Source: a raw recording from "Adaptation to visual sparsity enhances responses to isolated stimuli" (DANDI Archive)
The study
The authors image genetically targeted neurons of the motion-vision pathways in the optic lobe of living, head-fixed Drosophila by two-photon microscopy while the fly views light and dark patterns. They ask how these neurons adapt to stimulus sparsity, that is, whether contrast changes are rare and isolated or dense.

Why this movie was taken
It is one of many recordings across cell types and flies, not chosen for what it shows, and may be uneventful. Mi1 neurons, ON-pathway (brightening) medulla cells, express the calcium sensor GCaMP6f (genotype +;UASGC6f;R19F01; brighter = more calcium) in a female 2-7 days old. One plane. Top: background-subtracted fluorescence. Bottom: change from each pixel's median in this clip (grey none, white brighter, black dimmer). First minute (0-59.69 s) of a 15 min recording; 195 frames, each averaging 4 raw frames, about 0.31 s apart at the stated 13 frames/s (the file also carries a conflicting rate of 3). Smoothed, fixed contrast; no motion or bleaching correction was added for this clip. Stimulus identity and times, spatial scale and orientation are not recorded. Speckle is photon noise; paired black and white edges may be tissue motion; faint stripes may be stray stimulus light.

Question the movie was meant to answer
Does calcium in Mi1 neurons change during visual stimulation, and if so when, where and in which direction?

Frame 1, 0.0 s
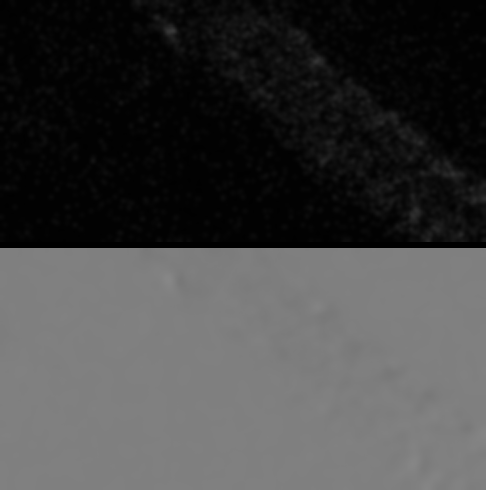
Mi1 neurons carry brightening signals through the fly's medulla, and here their calcium is low and close to its typical level for the minute. From other work, each visual column holds one Mi1 cell, whose fibre runs across the medulla with arbors in layers M1, M5 and M9-10. The lamina neuron L1 depolarises at light decrements and releases glutamate, which is thought to inhibit Mi1 through GluClα channels. Brightening lifts that inhibition, so Mi1 depolarises, admits calcium and releases acetylcholine onto T4 direction-selective cells (PMC5435463). L1 is not the whole story: GABA receptors contribute, and Mi1 still responds when GluClα is removed from Mi1 alone (PMC6845231).

The labelled neurites of many neighbouring Mi1 cells form the dim oblique band, probably a slice along the medulla with columns side by side. Its slightly stronger margins with small bright spots may be arbor-rich layers, though individual columns cannot be resolved and I cannot tell the outer from the inner face. GCaMP6f is dim when calcium is low, which fits the faint signal, though weak expression would look similar.

The change map is nearly flat across the band. The light and dark pair at the bright spot near one end suggests slight tissue displacement rather than activity. The experiment asks whether light and dark patterns push calcium up or down, together or column by column, and whether dense or sparse contrast alters those responses.

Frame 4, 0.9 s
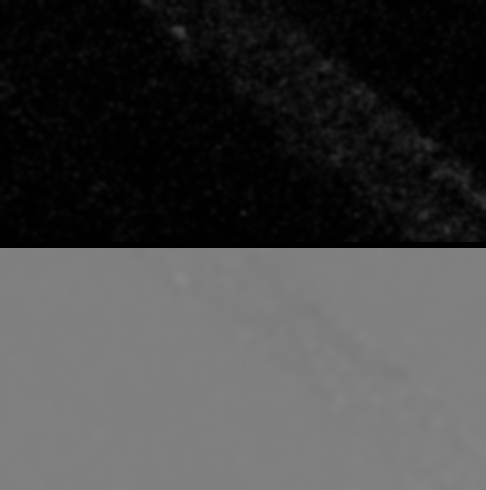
Mi1 calcium stays near its typical level through this first second, with no rise or fall that outlasts the flicker between neighbouring frames in any stretch of the medulla. What does change is position: the bright spot beside the band and the spots along the band's margin all shift a little in the same direction. That supports the earlier reading that the tissue is moving, probably because the living fly's brain shifts with muscle or gut movements, and the faint light and dark mottling in the change map follows from it.

In other recordings, a brightening step raises Mi1 calcium within a few hundred milliseconds, so a strong, synchronous response should have spanned several of these frames. Its absence suggests that no effective brightening reached these columns together. Weak or single-column responses could still be lost in the photon noise, and a stimulus may not yet have begun.

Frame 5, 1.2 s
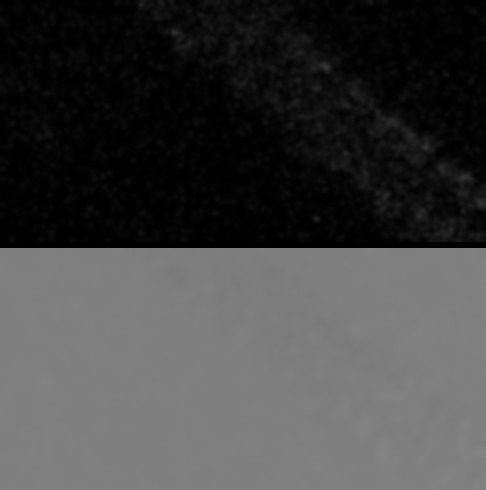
Mi1 calcium still shows no clear response. The change map stays almost flat along the band, and the faint lightening toward one end, mostly along its margins, is no stronger than the flicker between earlier frames. If those margins are arbor layers, they are where a response would probably show best, because arbors pack the most membrane and calcium channels into each pixel. So the lightening is worth following, but one frame cannot separate a small calcium rise from photon noise.

The bright spot beside the band fades from slightly above its median to slightly below it, while the neurites near it hold steady. GCaMP6f could lose signal this fast as calcium is cleared, but a small neurite or cell body drifting partly out of the thin focal plane is at least as likely, given the tissue movement already seen. With no stimulus record, the quiet cannot be assigned to darkness, steady light or ineffective contrast.

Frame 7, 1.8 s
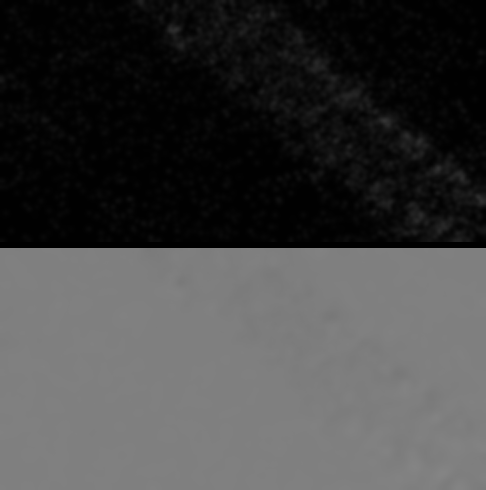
Mi1 calcium still shows no response that stands apart from movement and noise. Spots along one margin of the band shift slightly in a shared direction by 1.8 s, leaving small dark patches just outside their new positions in the change map. Columns gaining or losing calcium would brighten or dim in place, so tissue displacement explains these patches better than inhibition of Mi1 by L1.

The bright spot beside the band stays about as dim as it became at 1.2 s, with a dark patch immediately next to it. Displacement within or through the focal plane still seems likelier than calcium clearance, but the spot has not recovered, so this frame does not decide between them.

The faint lightening toward one end of the band persists because the rest sits slightly below its median. That gradient does not change from frame to frame, so it is not a calcium rise. It would arise if the darker columns are the more active ones over the minute: their activity would lift their own median, so their resting level would read as slightly dark.

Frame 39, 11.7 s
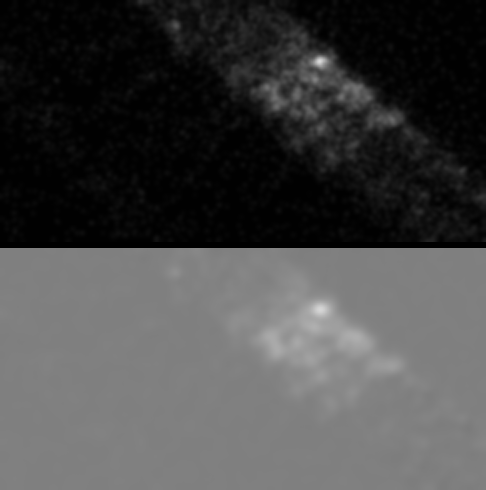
Mi1 neurons now respond strongly and repeatedly: between 4 and 11.7 s calcium surges four times, about 2 s apart. Each surge rises within a frame or two and nearly at once in columns along the middle stretch of the band and, more weakly, toward one end, the near end. Speckle outside the tissue, probably stray stimulus light, jumps for about 1.1 s with each surge. At 4.0 s it is already up while calcium is still at rest, so calcium follows light onset, as expected if brightening relieves L1's inhibition.

In the fourth surge the light returns near 10.2 s, while the third surge's tail is still fading, and calcium peaks near 10.8 s. It has begun to fall by 11.1 s with the light still on, then drops to about a third of its peak by 11.7 s after the light ends. In other flies, too, Mi1's response to a long flash is transient and settles to a plateau (PMC6845231). The fall in darkness fits calcium extrusion and GCaMP6f unbinding.

At the peaks, strands crossing the band and regular beads along one margin stand out, probably single-column fibres and an arbor layer, so columns can be partly resolved after all. The opposite, far end barely responds, perhaps because its columns view unstimulated space.

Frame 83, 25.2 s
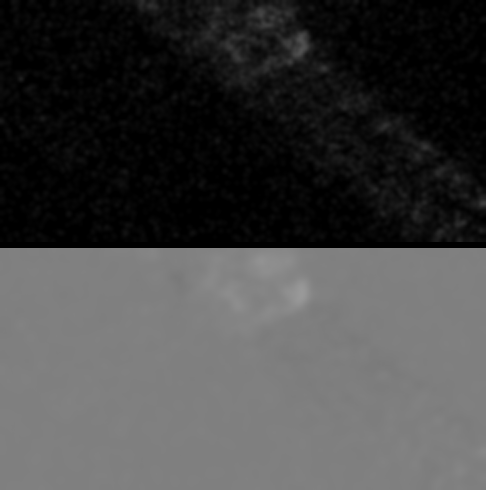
Mi1 columns near one end begin a new response at 25.2 s, within one frame and across the band's full depth, including both margins. They stop along a line that crosses the band, roughly parallel to the columns. Paired light and dark edges are absent, so activity explains the rise better than movement. These near-end columns had also joined the flash responses; what is new is that the middle stretch stays quiet, so brightening has probably reached only part of visual space. Stray light outside the tissue has crept up since about 23.5 s, less abruptly than with the flashes, as a bright shape entering the fly's view would do.

Three more flash responses came first, peaking near 12.7, 14.9 and 16.8 s. They were as large as the earlier four, so the cells did not visibly tire. Calcium was back at rest by about 19 s.

At 22.2 s the far end, weak until now, briefly lit up alone: one strand and a margin bead rose within a frame and faded by about 23.4 s, while stray light stayed flat. That may be spontaneous or very local input to one or two columns. The slightly dark band from 23.4 to 24.9 s is at its ordinary resting level, so it gives no sign of inhibition by L1.

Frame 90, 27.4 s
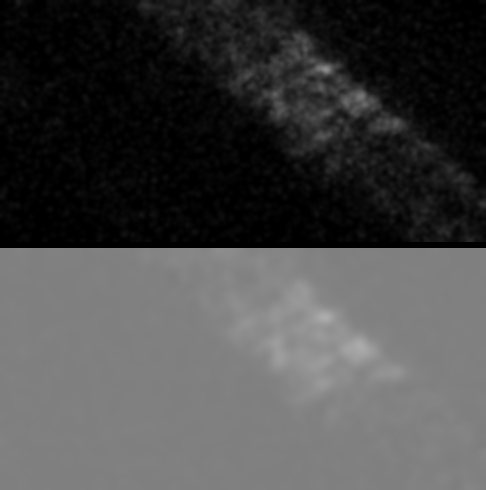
Mi1 columns switch on one after another, so calcium sweeps along the medulla instead of staying in one group. From 25.2 to 26.5 s the sharp boundary between active and quiet columns advances into the adjoining stretch. The first columns are already dimming by 26.5 to 26.8 s, while those at the front stay bright. A bright edge or bar moving across the fly's view would probably do this, relieving L1's inhibition column by column; neighbouring flashes in sequence could too.

Beyond the front, the far columns rise only faintly. From 26.8 to 27.4 s the whole active stretch dims as calcium falls, the near end leading the front by about half a second and the margin beads staying brightest. Stray light outside the tissue remains raised at 27.4 s, so the stimulus is probably still on. The decay then reflects a bright region that has moved past these columns, or a transient response, blurred by GCaMP6f's slow off-rate.

At the peak, thin fibres leave the margin opposite the large beads, and faint spots well beyond them brighten in the same order as the columns. If these are Mi1 cell bodies, that margin is the outer face, and the beads are probably M9-10 terminals.

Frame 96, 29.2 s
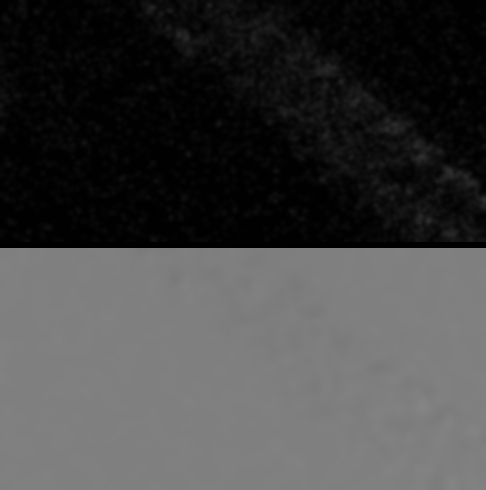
Mi1 calcium returns to baseline, ending the response that swept along the medulla. The active columns lose roughly half their added signal between 27.4 and 27.7 s, keep only a trace at 28.0 s, and are close to their resting level by 28.6 to 28.9 s. The near-end columns, first to rise, are also first to clear, and the margin beads are among the last parts to stand out. This fits calcium being pumped out after the depolarising drive left each column, with GCaMP6f unbinding setting part of the pace.

The far columns never take over the activity, so the sweep stopped there. Stray light outside the tissue stays raised until about 29 s, after calcium has fallen, so the stimulus probably did not end with the response. More likely the bright bar or edge moved on into space that the active columns do not view, and the far columns look beyond it or respond only weakly, as during the flashes.

By 29.2 s small dark patches dot the band. L1 inhibition in darkness could lower calcium, but their patchiness, with faint light spots toward the far end, looks more like slight tissue movement and noise.

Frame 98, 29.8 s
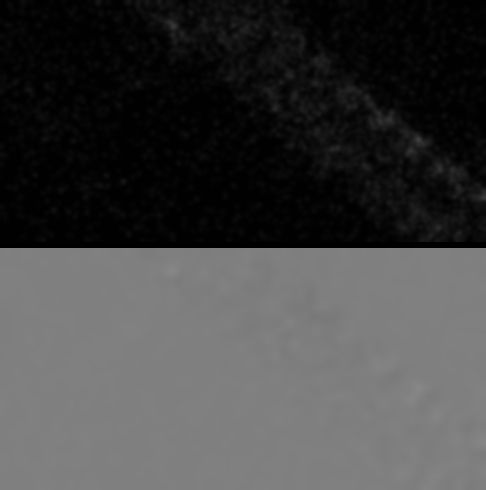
Mi1 calcium stays at baseline, with no new response in any group of columns. Both the stretch that has just been active and the far columns remain close to their median through 29.8 s, so the sweep neither resumes nor rebounds. That suggests no effective brightening is reaching these cells, although a weak response in a single column would be lost in the noise.

The tissue itself moves. The bright spot beside the band and the beads along the neighbouring stretches of margin shift together by about a bead's width, and the beads look smeared at 29.5 s but sharper at 29.8 s. The faint light spots on these beads, with darker patches beside them, therefore probably mark displacement or a small focus change rather than calcium entry. The dark patches seen at 29.2 s also rearrange instead of deepening in place, which weakens the case for inhibition by L1, though it does not exclude a small effect.

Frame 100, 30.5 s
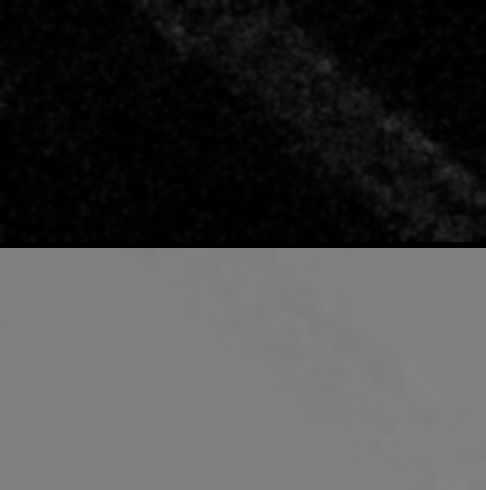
Mi1 calcium stays at baseline, now about two seconds after the sweep faded. No group of columns rises together across the band's depth, as they did at 25.2 s, and the change map becomes flatter. Both the recently active stretch and the far columns sit at or only marginally below their median, so no clear rebound or undershoot follows the response. Calcium clearance therefore looks complete within what GCaMP6f can resolve here, and probably no strong brightening is reaching these cells.

The light spots on the margin beads at 29.8 s vanish by 30.5 s as the beads and the bright spot beside the band shift together by a fraction of a bead's spacing. This supports the displacement reading over calcium entry into single terminals. One bead farther along the margin stands out at 30.2 s and weakens by 30.5 s. Its neighbours do not follow, so a small focus change or noise is likelier than a single-column response.

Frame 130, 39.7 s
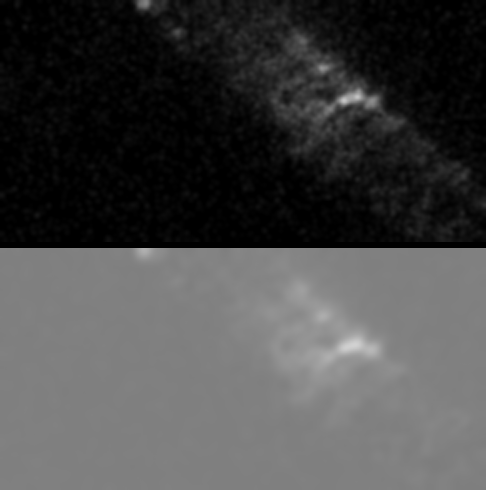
Mi1 neurons begin another calcium response, with one column or small cluster leading in strength. It starts with a weak rise at the near end at 38.2 s, which shifts to the middle stretch by 38.8 to 39.1 s as the near-end columns fade. Stray light outside the tissue creeps up from about 37.5 s, so a weak or partial brightening has probably passed over these columns.

By 39.4 s calcium jumps in a margin bead cluster and the fibre leading from it into the band, and both strengthen by 39.7 s as neighbouring columns on the near-end side join. Columns on the other side rise only faintly. Such a boundary suggests local brightening relieved L1's inhibition, though the strong activity does not yet advance as in the earlier sweep. Dark partner edges are absent, favouring activity over movement, although focus or stronger expression could exaggerate the fibre.

Near the end of the band, a spot at the field edge brightens from 38.2 s, ahead of most columns, and weakens after 38.8 s. It also lit up with every earlier response and the tissue has not shifted to bring it in, so it is probably an Mi1 neurite or arbor at the near end rather than a chance arrival.

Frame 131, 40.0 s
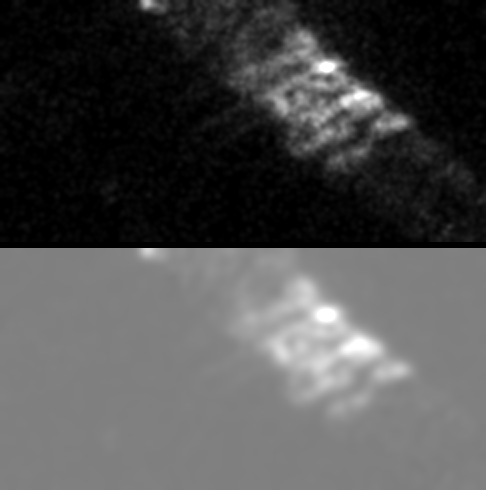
Mi1 calcium surges across the middle stretch of the medulla within a single frame, turning the response led by one column into a group response. Neighbouring margin beads, the strands crossing the band and the opposite margin all brighten in place, without dark partner edges. Calcium is therefore rising along whole Mi1 fibres, as expected if brightening has relieved L1's inhibition of several columns. A bead that was only modestly raised at 39.7 s is now the brightest, so the first cluster's lead probably reflected slightly earlier onset rather than a lasting difference in strength.

The active edge also moves on by about one column: the next bead and its fibre, only faintly raised at 39.7 s, now light up, while columns beyond stay quiet. This updates the 39.7 s note, which saw no advance, though one step could be a delayed neighbour rather than a moving stimulus.

A very faint line continues beyond the margin opposite the beads, weakly supporting that side as the outer, cell-body face.

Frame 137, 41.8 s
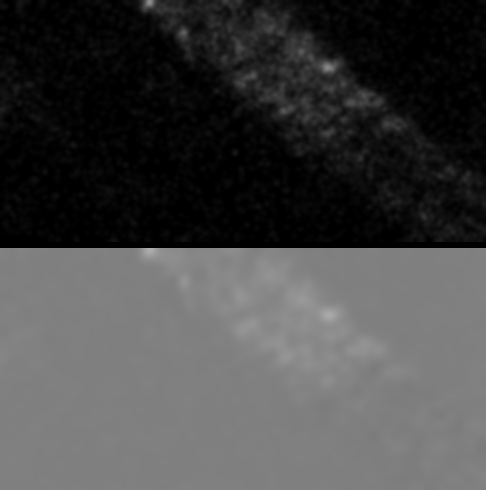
Mi1 calcium reaches its strongest level near 40.3 to 40.6 s while activity spreads along the medulla away from the far columns. From 40.3 to 40.9 s, columns toward the near end join across the band's depth while the middle stretch begins to dim. That order suggests brightening moved across visual space, opposite in direction to the 25 s sweep, which advanced toward the far columns. The sharp boundary with the far columns stays fixed, so the one-column step noted at 40.0 s was probably a delayed neighbour rather than an advancing front.

From 40.9 s calcium falls in all active columns, the front farthest from the near end leading by about half a second, and by 41.8 s a weak residue is left, strongest at the margin bead. Stray light outside the tissue stays raised throughout, so the bright region has probably left these columns' view rather than switched off.

Thin fibres leave the margin opposite the beads most clearly near the peak, strengthening the case for the outer face. Faint spots beyond them light in the same order as the columns. That localised sequence fits cell bodies activated in turn better than stray light, which would not follow the columns.

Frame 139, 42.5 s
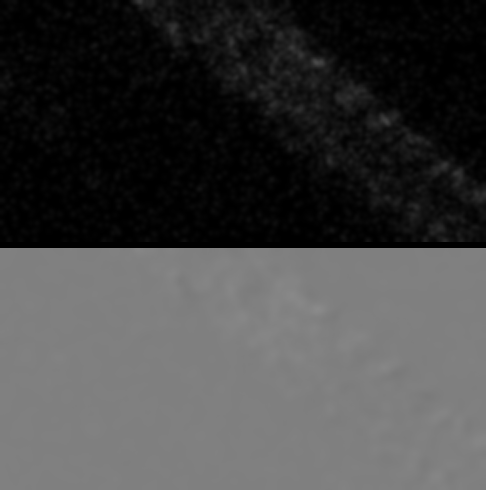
Mi1 calcium falls nearly to baseline, closing the response that peaked near 40.3 to 40.6 s. The margin bead that held the strongest residue loses most of its added signal by 42.2 s, and at 42.5 s the recently active stretch is only faintly above its median. That fits continued calcium clearance and GCaMP6f unbinding, with no sign of new brightening-driven input.

The tissue also jumps. The beads shift together along the band, toward the near end, and look smeared at 42.2 s, as if they moved during the averaged frame. Smearing and a focus change may exaggerate that frame's drop, but the beads sharpen again at 42.5 s and remain dim, so calcium probably did fall. Farther along, light spots with dark neighbours mark displacement rather than activity in the far columns.

The spot at the field edge nearly disappears as the same movement carries it outward, so its loss cannot be read as calcium clearance.

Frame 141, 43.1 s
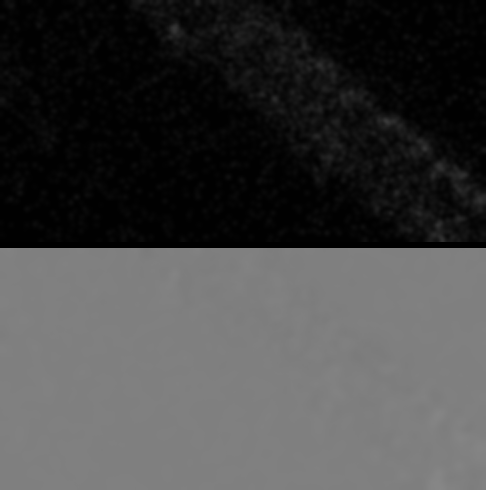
Mi1 calcium completes its return to baseline, so the response that began near 39.4 s is over. The formerly active columns keep a faint surplus across the band's depth at 42.5 s, lose most of it by 42.8 s, and merge with their median by 43.1 s, roughly 2.5 s after the peak. The loss extends into the interior as well as the margin beads, which fits calcium extrusion with no renewed brightening drive. Through the last second the signal fell by about half in each 0.3 s frame, as fast as after the brief flashes. Clearance is therefore not unusually slow. The long span reflects the larger peak and the drive leaving neighbouring columns in turn.

Small dark patches along the margin are no stronger than the movement-related mottling seen before, so they do not establish an undershoot or inhibition by L1. The beads still shift slightly, and the spot at the field edge shows weakly at 42.8 s before fading, again better explained by displacement. Faint light spots in the far columns never join into a response spanning the band.

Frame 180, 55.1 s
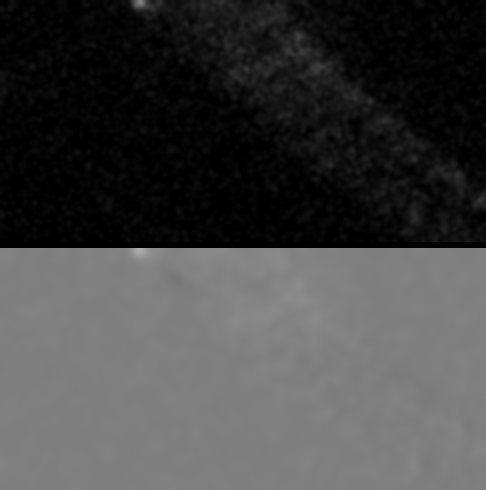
Mi1 neurons begin another calcium response, again led by columns at the near end. The band rests from 53.2 to 54.5 s; by 55.1 s these columns brighten clearly, across the band's depth and at both margins. The middle stretch rises only faintly and the far columns stay quiet, so brightening has probably reached one part of visual space. Stray light outside the tissue has been raised since about 53 s, well before the cells respond. A shape crossing other parts of the view before reaching these columns would fit.

A full response came in between, near 47 s. Near-end columns rose first at 45.8 to 46.2 s, the middle stretch peaked near 46.5 to 47 s, and the near end cleared about half a second before the middle, so this sweep also ran toward the far columns. Calcium was back at rest by about 49 s, although stray light lasted until about 50.5 s.

The bright spot beside the band fades during tissue movement near 50 s and leaves a lasting dark patch, probably because it left the focal plane. It is not the spot at the field edge, since both were visible together near 39 s. The edge spot begins to brighten at 54.8 s, with the near-end columns, suggesting linked calcium entry.

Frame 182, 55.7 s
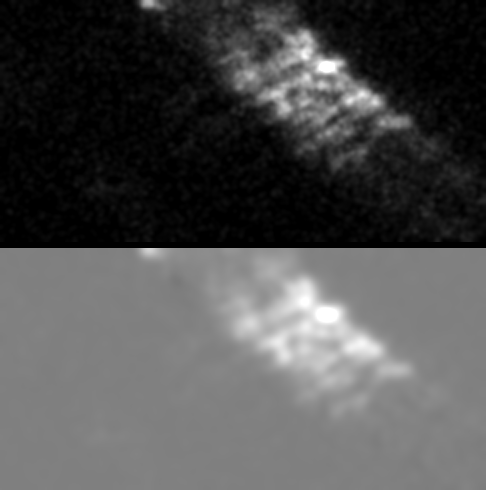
Mi1 calcium surges in the near-end and middle columns, and activity spreads toward the far columns. By 55.4 s the margin beads, the crossing fibres and the opposite margin are all strongly raised. By 55.7 s these brighten further, while the next margin bead and several fibres beyond it, barely raised at 55.4 s, switch on. Whole Mi1 cells are therefore gaining calcium in sequence, probably as a brightening edge or bar moves across visual space and relieves L1's inhibition. The direction matches the 25 s sweep and opposes the 40 s spread, although slower, weaker drive at the group's edge could also delay those columns.

No clear dimming follows behind the front, so calcium is still rising or near its peak; a broad stimulus or GCaMP6f's slow decay could keep the first columns bright. The far columns rise only faintly. A thin fibre leaves the opposite margin at 55.4 s, again suggesting the cell-body side.

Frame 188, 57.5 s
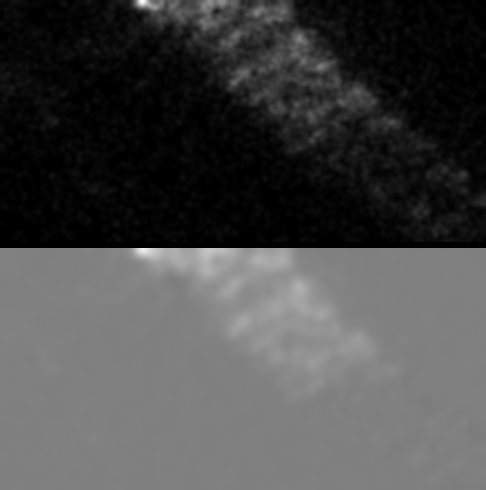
Mi1 calcium peaks around 56.0 to 56.3 s, and activity then shifts back toward the near end. At 56.0 s the front columns strengthen, with their margin bead and crossing fibres clearly lit, but the advance stops there. Those columns, the last to join, fade first by 56.6 to 56.9 s, followed by the middle stretch, which keeps about a quarter of its surplus at 57.5 s. Meanwhile the outermost near-end columns, only weakly raised through 56.9 s, climb from 57.2 s and more than double by 57.5 s across the band's depth. Fresh calcium entry there during clearance elsewhere implies a new local drive. One edge moving toward the far columns cannot explain it, so the bright region probably reversed or a second one appeared.

Thin fibres leave the margin opposite the beads at 56.0 to 56.3 s. The faint haze beyond them also shifts toward the near end, supporting cell bodies there, though stray light remains possible.

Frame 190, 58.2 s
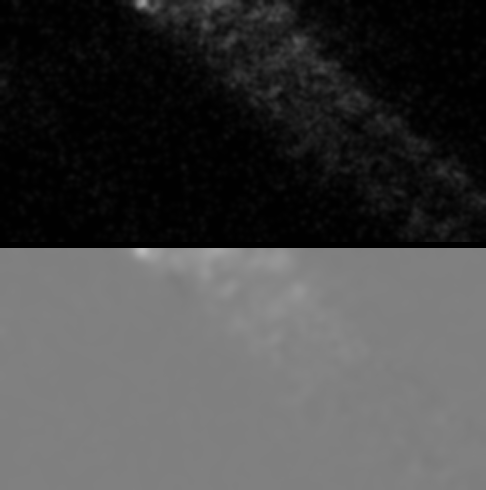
Mi1 calcium falls throughout the active group, so the late near-end activity was brief. Columns that were raised across the band's depth at 57.5 s have already dimmed at 57.8 s, and by 58.2 s only a weak surplus remains, strongest toward the near end. The middle stretch, including its margin bead, approaches its median first, matching the order in which drive shifted toward the near end.

The fibres and both margins fade in place without growing dark edges, which fits calcium clearance and GCaMP6f unbinding after brightening-driven input weakened. Stray light outside the tissue returns to its dark level by about 58.2 s, so this time the stimulus probably did end as the response faded. Nothing spreads to the far columns, which stay near baseline.

The spot at the field edge keeps its position, stays bright at 57.8 s and then loses about a third per frame, much like the near-end columns beside it. It needs no slower clearance of its own; it probably belongs to one of those late-driven cells, although small depth shifts remain possible.

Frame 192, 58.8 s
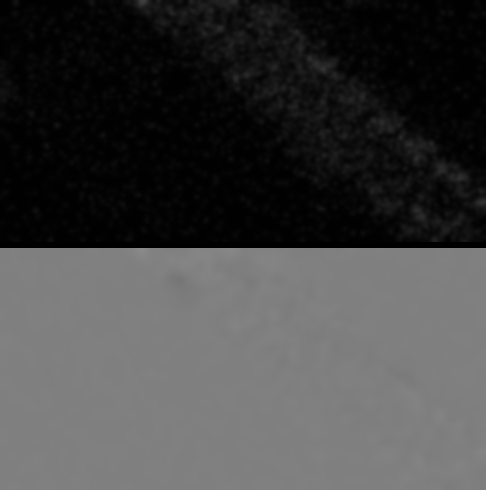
Mi1 calcium returns to baseline in the near-end columns, ending the response that began near 55 s. The surplus across the band's depth shrinks sharply by 58.5 s, with a near-end margin bead still standing out, and the change map is almost flat by 58.8 s. These columns clear their calcium about 1.3 s after their late activation at 57.5 s. Once the drive is gone, the signal falls by about half or more in each 0.3 s frame, as it did in the final decay after the 40 s peak, so clearance is similar; the longer span there came with a larger, staggered response.

The spot at the field edge also fades to a trace, together with the near-end columns and without moving, so falling calcium probably explains most of its dimming. The dark patch at the usual place of the bright spot beside the band persists; that separate structure is probably still out of the focal plane. The far columns stay near their median, without a detectable undershoot.

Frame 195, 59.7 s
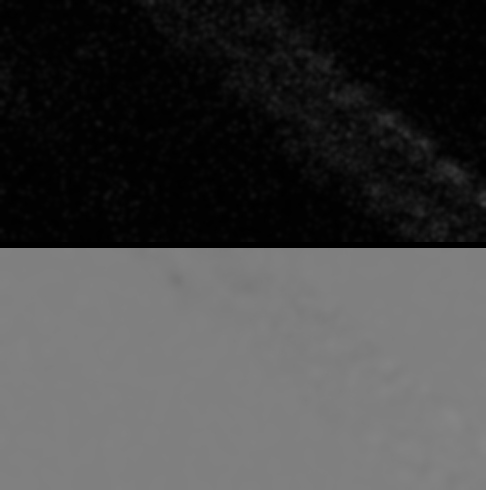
Mi1 calcium ends the minute at baseline, with no new response following the near-end columns' recovery. Near-end and middle columns settle by 59.7 s at about the same resting level they held before the first response, so there is no undershoot to attribute to L1. The far margin beads look a little brighter and sharper from 59.4 s, but they also shift slightly outward and the band's interior does not rise with them. A small focus change is therefore likelier than a response, although weak calcium entry confined to the terminals is possible.

The spot at the field edge all but disappears with its column's calcium. The dark patch beside the band persists, so the structure that used to lie there has not come back into focus.

Across the minute, Mi1 calcium changed by transient rises. Seven came about 2 s apart from 4 to 18 s, nearly together across columns and in step with stray light. Four slower ones followed near 26, 40, 47 and 56 s, moving between columns, besides a brief local rise at the far end at 22 s. That fits repeated, spatially changing brightening, though the stimulus itself is known only from its stray light. No clear decrease below rest was resolved.

